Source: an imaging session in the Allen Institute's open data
# A motor cortex neuron gains one burst and loses another

For sixteen minutes, a mouse's water supply depended on one neuron in its motor cortex. When the cell fired after a tone, a spout moved toward the mouth. The mouse improved quickly and more than doubled its rate of reward. Yet by the time it was earning water fastest, the neuron was, on average, no more active than at the start, or than at rest.

What changed was when it fired. At first it burst mostly after the mouse had finished drinking, when firing earned nothing and delayed the next trial. Ten minutes later that burst had nearly gone, and the cell fired just after the tone with a different mix of partners. Then, within about twenty seconds, the recorded circuit stopped answering and fell nearly silent. The neuron went on to give its two largest bursts of the session, both too late to earn anything.

## The circuit and the task

The cells lie 125 µm below the surface of primary motor cortex, in upper layer 2/3. Excitatory neurons of this layer combine input from sensory cortex, frontal cortex and thalamus, and they excite one another and the deeper output cells. In this five-month-old male mouse, whose earlier training is unknown, they carried the slow calcium indicator GCaMP6s. Twenty-four hand-picked cells were followed by two-photon microscopy at 19 frames per second, for nearly four minutes of rest and then for 80 trials.

Activity is given as ΔF/F, the fractional rise in brightness, so 1.0 is a doubling. A "burst" is a calcium transient of at least 0.8, which probably reflects several spikes. The "background" is the mean signal of ten nearly silent cells, a stand-in for the surrounding mesh of axons and dendrites.

One cell, the target neuron, controlled the spout. Each trial began with the spout withdrawing and a tone sounding, together called the cue. The brighter the target became above a fixed threshold, the faster the spout stepped forward, with a delay of about 0.08 s. If it covered 6 mm within ten seconds, a lick released water. The next trial could not start until the target had fallen quiet.

In a large study of this task, mice learned within minutes, and the target changed more than most surrounding cells (Daie and colleagues, 2026, preprint). The present session had one addition. After every trial the rig triggered blue-light photostimulation for 0.9 to 4.0 s. The mouse had received an unidentified virus, but the records do not say what, if anything, the light acted on. This bears on several results below.

## 1. The target changed its timing while its average activity ended where it began

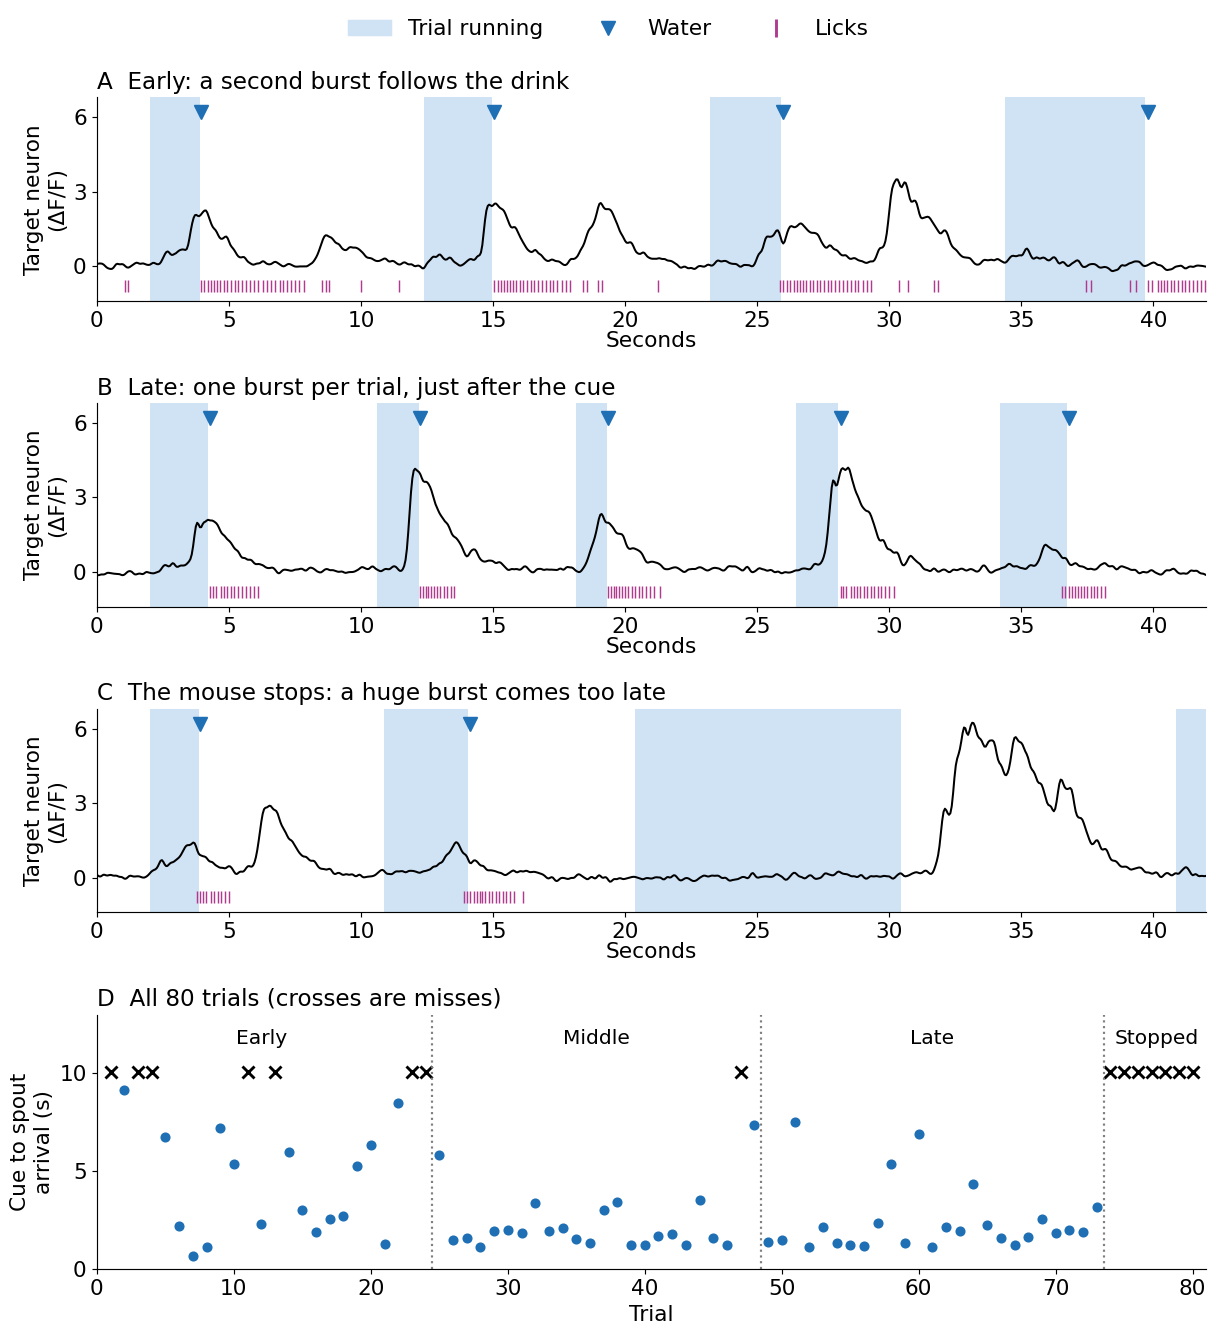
The session falls into early trials (1–24), middle trials (25–48), late trials (49–73) and seven final trials in which the mouse stopped working. The target brought the spout within reach on 17 of 24 early, 23 of 24 middle and all 25 late trials. The median time it took, counting misses as ten seconds, fell from 6.2 s to 1.8 s and then held at 1.9 s. Rewards rose from 3.0 to 5.1 to 6.6 per minute, the last rise coming mostly from shorter pauses between trials.

Early on, only 8 of the target's 27 bursts (30%) began while a trial was running. Late, 22 of 26 did (85%), although running trials now filled less of the time, 27% against 42%. Its cue response, the rise in activity over the two seconds after the cue, tripled from 0.30 to 0.92.

Its mean activity was 0.42 at rest, 0.39 early, 0.64 in the middle and 0.40 late. The middle peak marks the period when the cell produced both its old burst and its new one. Bursts did become more frequent, from 3.5 per minute at rest to 6.8 late, but they were smaller. Bursts within trials peaked at a median of 1.7, against 3.1 at rest, and did not grow with practice.

Success alone is weak evidence of control, because the threshold was low. Six of the 17 early rewards came without any burst. The target's resting activity, played through the same spout rule from quiet moments, would have won 54–65% of trials. Speed is more telling. Resting activity would have delivered the spout within three seconds on only 10–14% of trials, and late activity with randomly timed starts on 39%. The real late figure was 80%.

The target therefore came under the control of the cue. A general rise in its excitability fits poorly, since that should have made bursts more frequent between trials too. More probably, an input active just after the cue became stronger or more reliable.

## 2. A second burst followed drinking, then faded

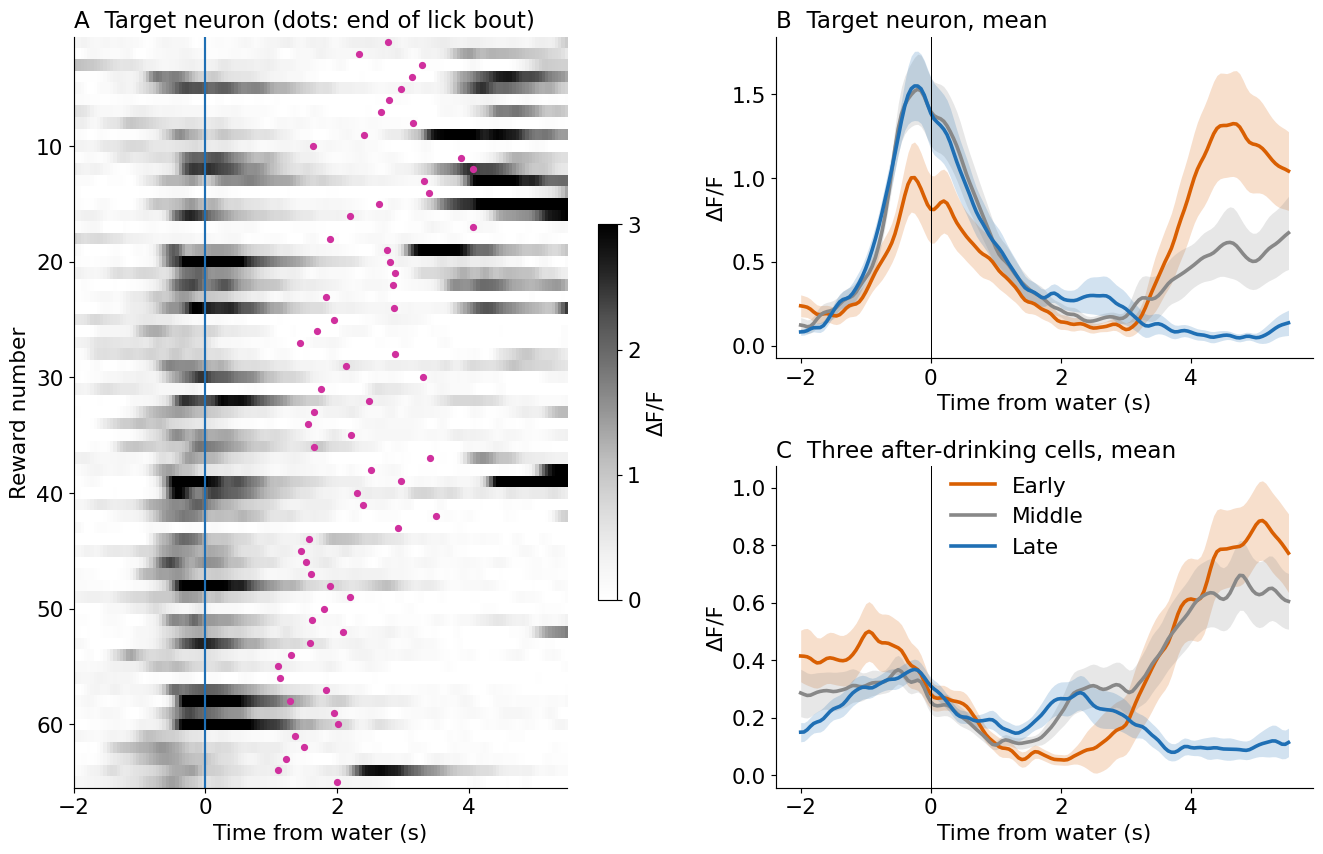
The circuit was quiet while the mouse drank. From 0.75 s after water until the lick bout ended, the 24 cells produced 29 bursts, where chance timing predicts 83. The target produced one in 100 s of drinking.

Once the licking stopped, the target often fired again. This second burst began a median of 3.8 s after water and 0.9 s after the bout ended, and it came after the bout in 23 of 24 cases. In early trials this activity was on average at least as large as the activity that had earned the reward (panel B; shading is the standard error). The burst appeared within 5.5 s of 13 of 17 early rewards, 9 of 23 middle rewards and only 2 of 25 late rewards. No new cue ever came that soon, so the faster pace of late trials did not simply hide it. The eight misses made while the mouse was still working were followed by only three small bursts, about the resting rate.

Three other cells, here called after-drinking cells, behaved alike. Their activity 3 to 5.5 s after water fell by 77–85% from early to late trials. Two of them tracked the end of licking, firing later when the bout ran longer (rank correlations 0.50 and 0.42). The target's own onset did not (0.07), so it is unlikely to be a simple rebound from inhibition during licking. One guess is that these cells accompany something the mouse does after a drink, such as shifting its posture or wiping its face.

The second burst had a cost. The target's activity held up the next trial by an average of 2.6 s per reward early and 0.6 s late. In the study by Daie and colleagues the pause between trials lengthened with learning, by about 1.2 s over 40 trials, because target activity lingered. This cell went the other way.

It is tempting to say that the mouse learned to drop a costly burst, but a duller account fits in part. Lick bouts shortened from 3.0 s to 1.6 s over the same period, as expected of an animal becoming less thirsty. With bout length taken into account, the decline in this activity was no longer reliable (correlation −0.18, p = 0.15), though the burst still became rarer (−0.27, p = 0.03). Nor did the new burst displace the old. The two coexisted for about four minutes, and a strong first burst was, if anything, followed by a stronger second one.

## 3. The two bursts came with different mixes of partners

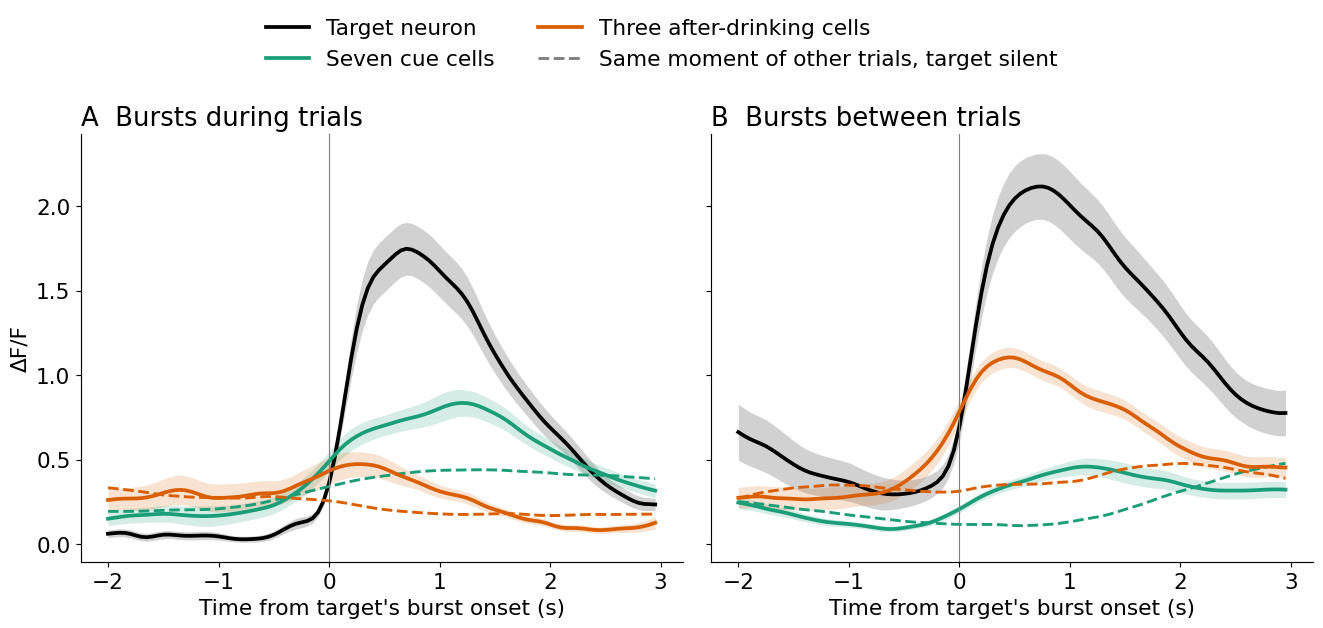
In the first 48 trials both kinds of burst were common. Within trials the target's most active companions were seven cue cells, described in the next section. Between trials they were the three after-drinking cells. One after-drinking cell reached 1.32 at the start of between-trial bursts but only 0.53 in within-trial bursts. One cue cell showed the reverse, 0.35 against 0.97.

The other 23 cells were enough to tell which kind of burst the target was making. On held-out trials their pattern identified 56 of 63 bursts (89%), where shuffled labels gave 52%. Part of this reflects the phase of the trial, since matching moments with the target silent could be told apart 67% of the time. The size of the target's own burst did not differ reliably between the two kinds.

Both groups joined both kinds of burst. Compared with those silent moments (dashed lines), the cue cells were raised about equally, by 0.28 within trials and 0.23 between them. The after-drinking cells made the difference, being raised by 0.21 within trials and 0.68 between them.

When an after-drinking cell burst with the target between trials, it started first in 77% of cases, which argues against the target setting it off. Within trials, cue cells led about as often as they followed. A plausible arrangement is that two streams of input converge on this neuron, shared with overlapping groups of cells. At rest it was among the most widely coupled cells, with a mean correlation to the others of 0.38 against a typical 0.26. A cell that can be reached by several routes may be easy to condition, because the animal need only favour a route that already exists. That is a hypothesis, as no connections were measured.

## 4. The cue started a loose sequence, and another cell gained more than the target

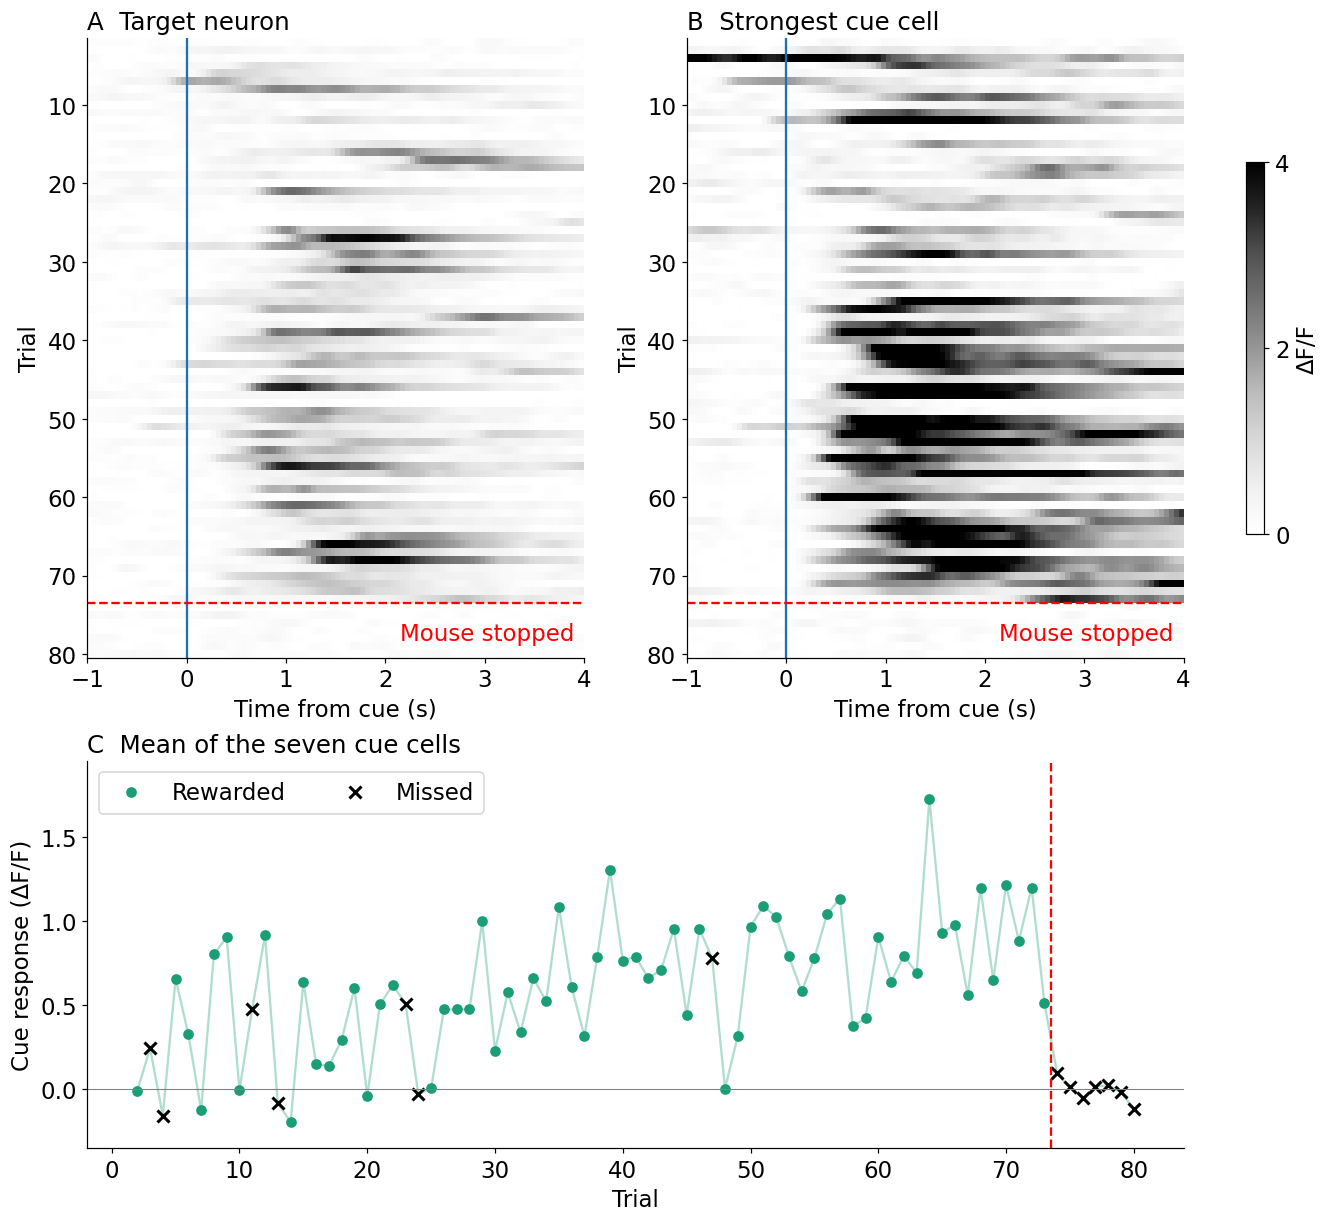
Nineteen of the 24 cells brightened reliably after the cue, but most did so about as little as the background. Only eight, the target and the seven cue cells, had substantial responses of their own. These exceeded the background's contribution by 0.19 to 1.42, while no other cell exceeded it by more than about 0.1.

From trial 25 on, their average responses were staggered. The background reached half its peak 0.20 s after the tone. Four cue cells followed at 0.25, 0.38, 0.40 and 0.55 s, the target at 0.70 s, and two more at 0.75 and 1.03 s. The last, at 1.53 s, was mainly following the reward (section 6). The order was loose. On a typical trial five of the eight cells burst, and pairs kept their average order 68% of the time.

The target is thus a middle member of the sequence, too slow for a direct response to sound. Its timing would suit a part in an action that the cue sets off. The first lick touched the spout at about 1.7 s, though earlier licks could have fallen short of it.

The whole group strengthened. The mean response of the seven cue cells grew from 0.31 early to 0.86 late, and six of the seven rose significantly across trials. The background grew in similar proportion, from 0.04 to 0.10. The strongest cue cell, which had no control over the spout, grew from 0.57 to 2.29 (panel B). That is nearly three times the target's gain. The target ranked third of the 24 cells in gain, or fifth when each cell is scaled by its own variability.

Such a rank is typical. Among the hundreds of cells per session sampled by Daie and colleagues, the target's gain just before reward stood at a median of the 86th percentile, so some other cells usually gained more.

The strongest cue cell did not dictate what the target did. From trial 25 on, their responses were nearly unrelated (correlation 0.14). On four of the seven slow or missed trials between 25 and 73, it gave responses of 3.6 to 4.3 while the target stayed at about 0.4 or below. Reward may have strengthened a broad cue-triggered drive, with some further input deciding whether the target joined in on a given trial.

## 5. The cue response switched off within two trials

The cue cells responded with 1.20 on trial 72, 0.51 on trial 73 and 0.09 on trial 74, a span of 18 s. Over the last seven trials they averaged −0.01, whereas their weakest late response had been 0.31. The background response vanished too, from 0.10 to under 0.01. The mouse earned no more water and no further lick was detected, even when the spout came within one step of the goal.

Spontaneous firing dwindled as well. The target and the seven cue cells went 62 s without a single burst, four times their longest silence at rest.

The cells remained able to fire. Shortly after two of these trials had timed out, the target reached 6.1 and 5.9, its largest peaks of the session. Its best within a trial had been 4.1. Eight other cells joined the first event and ten the second, including both cue cells and after-drinking cells. These two events kept the target's mean activity at 0.44, although it averaged only 0.04 while the final trials ran. Loss of optical focus, bleaching or exhaustion cannot explain a cell that ignores the cue and then fires like this.

The cue probably drives these cells only when the animal is in the right state. Brain-wide recordings have shown that a water-predicting cue spreads widely in thirsty mice and evokes only a brief response once they are sated (Allen and colleagues, 2019). Satiety after 65 rewards is the natural guess here, though drowsiness would also fit the general quiet. Lick bouts had been shortening for minutes while the cue response was still growing, so a gradual fall in thirst may have tripped an abrupt switch.

Brief lapses had occurred before. Six of the eight cues that followed an earlier miss also drew no response. A recent reward may help keep the circuit receptive, or a single lapse may span both trials. Trial 74, however, followed a reward, so a miss did not start the collapse.

## 6. One cell marked some spout arrivals with unusual precision

The slowest cue cell owed its late place to bursts that followed the reward. On 14 of the 65 rewarded trials it gave a large burst, with a median peak of 2.7, just as the rest of the circuit was falling quiet. Its steepest rise came 0.36 s after water, with a standard deviation of only 0.07 s. On those trials the water came anywhere from 1.2 to 6.1 s after the cue, so the cell was following the outcome. Water, spout arrival and the first lick were too close in time to separate.

Thirteen of the 14 bursts followed a fast final approach of the spout, as did 31 of the other 51 rewards. Ten came on trials with no lick detected before arrival, against 16 of the other 51. The burst was commonest just after performance improved, following 3 of 17 early, 9 of 23 middle and 2 of 25 late rewards.

The cell might be responding to a spout that arrives sooner than expected, or to the hurried movement this provokes. That is a guess from few events. It is not purely a reward cell, because it also fired at rest, closely in step with the target (correlation 0.68).

## 7. The active cells stayed active and the quiet cells stayed quiet

The 24 cells produced 753 bursts during the task, shared very unequally. The median cell burst 1.4 times per minute. Eleven cells burst less than once a minute, and the six busiest supplied 64% of the total. The median burst peaked at 1.7 and the largest at 6.8. The target's bursts fell to half height in about one second, a time set largely by the indicator.

The ranking of cells by burst rate was almost the same at rest as in the task (rank correlation 0.96). Every cue cell was already bursting more than twice a minute before the first trial, and no quiet cell became a strong participant. Stable differences in excitability or in total input probably decide which cells are available, though weak labelling or poor focus can also make a cell look quiet. On this time scale the task rearranged the firing of cells that were already active.

## What else could explain this

Movement of the brain is too small to account for the bursts. The image stayed within about 5 µm, and measured displacement explained 8% of the target's variance. The target's baseline brightness differed by about 1% between early and late trials, and its threshold never changed. Its cue response was about nine times that of the background.

Movement of the body is a real possibility, because licking was the only behaviour available to measure. The mouse may have learned a paw or face movement that these cells ordinarily accompany. Rising and then collapsing arousal could also contribute to the shared changes in the cue cells and the background.

The photostimulation period is the other open question. It began 2.3 s after each reward, or at the end of a missed trial, and the image dimmed by about 3% while it lasted. The second bursts typically began about 1.5 s after it started, and it shortened from 2.4 s to 1.3 s as they faded. Against a direct effect, none of the eight misses before the collapse brought a burst at that point, and the decline survived allowing for the period's length. But both of the huge final bursts began within a second of its end. No completed trial lacked this period, so a contribution from the light cannot be excluded.

This one session in one mouse shows that a layer 2/3 neuron can burst in two settings, with different mixes of partners, and that the balance between them can reverse within ten minutes while its mean activity ends unchanged. It also shows that the newly strengthened response can disappear in seconds while the cell remains fully able to fire. Whether the strengthening came from local synapses, from the areas that feed them or from a change in the animal's behaviour remains unknown.

